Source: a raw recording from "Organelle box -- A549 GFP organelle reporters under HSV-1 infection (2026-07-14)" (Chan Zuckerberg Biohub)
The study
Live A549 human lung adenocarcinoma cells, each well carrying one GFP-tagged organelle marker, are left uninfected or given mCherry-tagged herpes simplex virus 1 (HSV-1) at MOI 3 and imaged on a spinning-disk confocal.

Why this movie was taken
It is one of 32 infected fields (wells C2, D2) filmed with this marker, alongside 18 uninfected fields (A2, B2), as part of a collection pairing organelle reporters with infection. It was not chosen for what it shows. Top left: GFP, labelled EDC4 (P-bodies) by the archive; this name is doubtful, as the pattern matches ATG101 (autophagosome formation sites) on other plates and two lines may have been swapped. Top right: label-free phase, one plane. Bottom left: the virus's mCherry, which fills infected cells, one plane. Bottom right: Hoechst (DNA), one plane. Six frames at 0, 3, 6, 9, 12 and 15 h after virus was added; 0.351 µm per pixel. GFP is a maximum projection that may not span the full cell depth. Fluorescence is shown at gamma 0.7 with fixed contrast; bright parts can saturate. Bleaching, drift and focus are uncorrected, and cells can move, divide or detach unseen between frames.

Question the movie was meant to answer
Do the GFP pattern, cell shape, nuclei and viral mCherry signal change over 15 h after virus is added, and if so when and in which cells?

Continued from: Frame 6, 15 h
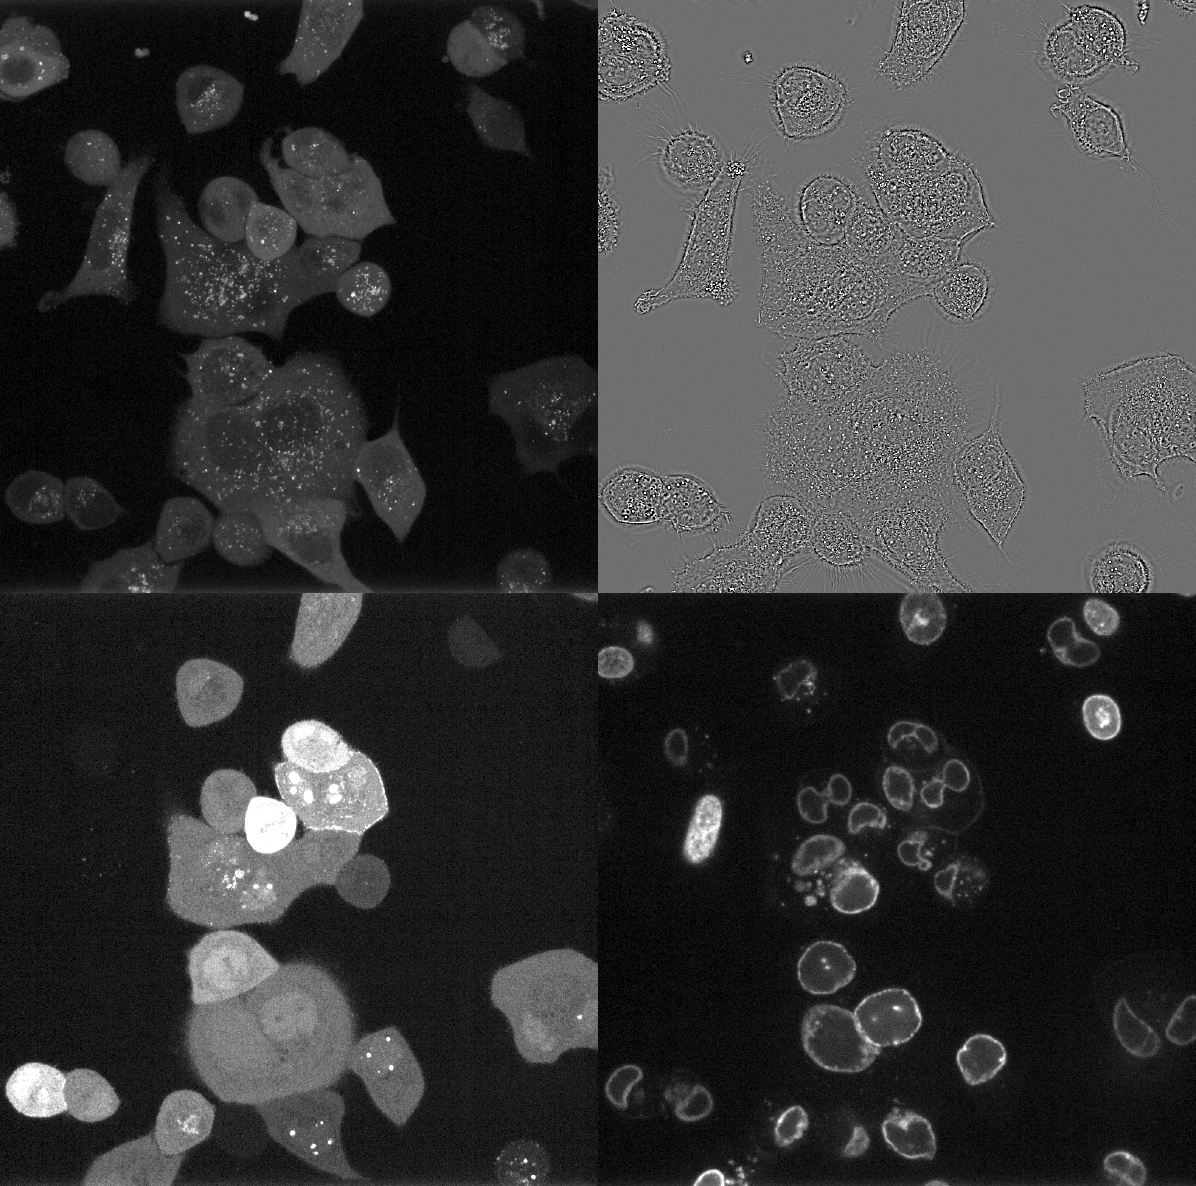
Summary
HSV-1 gradually takes over this A549 population, with timing that differs between cells. All cells are mCherry-negative at 0 h, when blebbing and multiple nuclei are already present, as in uninfected fields. One rounded cell begins viral expression by 3 h, several follow by 6 h, most of the field by 9 h and a few more by 15 h. Differences in entry, viral dose or cell state, or spread between cells, could explain the stagger. The culture retracts, mostly between 3 and 6 h and partly before mCherry is detectable: cell cover falls from 59 to about 40% of the field, while two uninfected fields rise from about 60 to over 80%.

Host chromatin moves to the nuclear edge, with possible first signs at 3 h, clear rims at 6 h and most infected cells affected by 9 h. At 12–15 h some nuclei are round, swollen and nearly empty of Hoechst signal. Growing replication compartments probably drive this, although no viral DNA or protein identifies them here. In several cells mCherry also gathers in bodies inside these hollow nuclei. Some infected cells later re-spread, so infection has not abolished adhesion. Diffuse GFP falls by nearly half in several infected cells, while puncta are kept or recluster in many. No infected cell visibly bursts by 15 h.

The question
Largely answered for three of the four readouts. Viral mCherry starts in one cell at 3 h and is widespread by 9 h; hollow nuclei are clear from 6 h and mature at 12–15 h. The elongated left cell stays mCherry-negative with a filled nucleus. Cell shape changes from 3 h, mostly by 6 h. All three infected fields examined, from two wells, lose cover and two uninfected fields gain it, so retraction goes with infection, although individual cells can round before they turn positive and some positives re-spread.

GFP dims with infection: the field total falls to about 40% of its start, and diffuse signal drops 42–46% in the first positive, upper and right-edge cells, against 17% in the elongated negative cell. Two uninfected fields keep their total, so bleaching alone does not explain the loss. Host shutoff of new protein is a likely cause but is not measured. Puncta have no uniform response: they become fewer in several island cells by 3 h, persist in the first positive cell, and stay abundant in the large and central cells at 15 h. The marker still needs confirming.

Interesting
1. Chromatin displacement may precede readily detectable reporter. A rounded left cell has a hollow nucleus with mCherry barely above background at 15 h, another looked similar at 9 h, and some mCherry-negative nuclei already have dark pockets at 3 h. Confidence is moderate, as focus, nucleoli and reporter sensitivity matter. Test with ICP4 or ICP8 staining, viral-DNA labelling and a replication inhibitor.

2. Infected neighbours may have fused, twice. Two large lower cells that are separate at 3 h share one outline by 6 h, and their nuclei touch by 12 h. The central cell and the mCherry-negative cell below it share one outline and even mCherry from 9 h, and by 15 h spread as one cell with two nuclei. Confidence is moderate, because identities are uncertain across gaps and overlap is possible. HSV-1 strains differ in fusing ability: clinical isolates rarely form syncytia, while gB or gK mutants readily do (PMC13556964). Test with faster imaging, a membrane dye and mixed differently labelled cells.

3. mCherry gathers inside hollow nuclei. In the lower cell of the upper pair, small nuclear dots at 6 h become a few large bodies by 9 h; lower-right and right-edge cells show similar nuclear spots, and another infected field does too. It also lines that upper cell's margin from 9 h and clusters between the nuclei of the central cell. These could mark viral assembly and exit sites, or aggregates of tagged protein, as some tagged VP26 capsid proteins form in nuclei (PMC3432071). The pattern is clear, but its meaning is uncertain because the tagged product is not stated. Test with capsid, glycoprotein, Golgi and lysosome markers, then correlative electron microscopy.

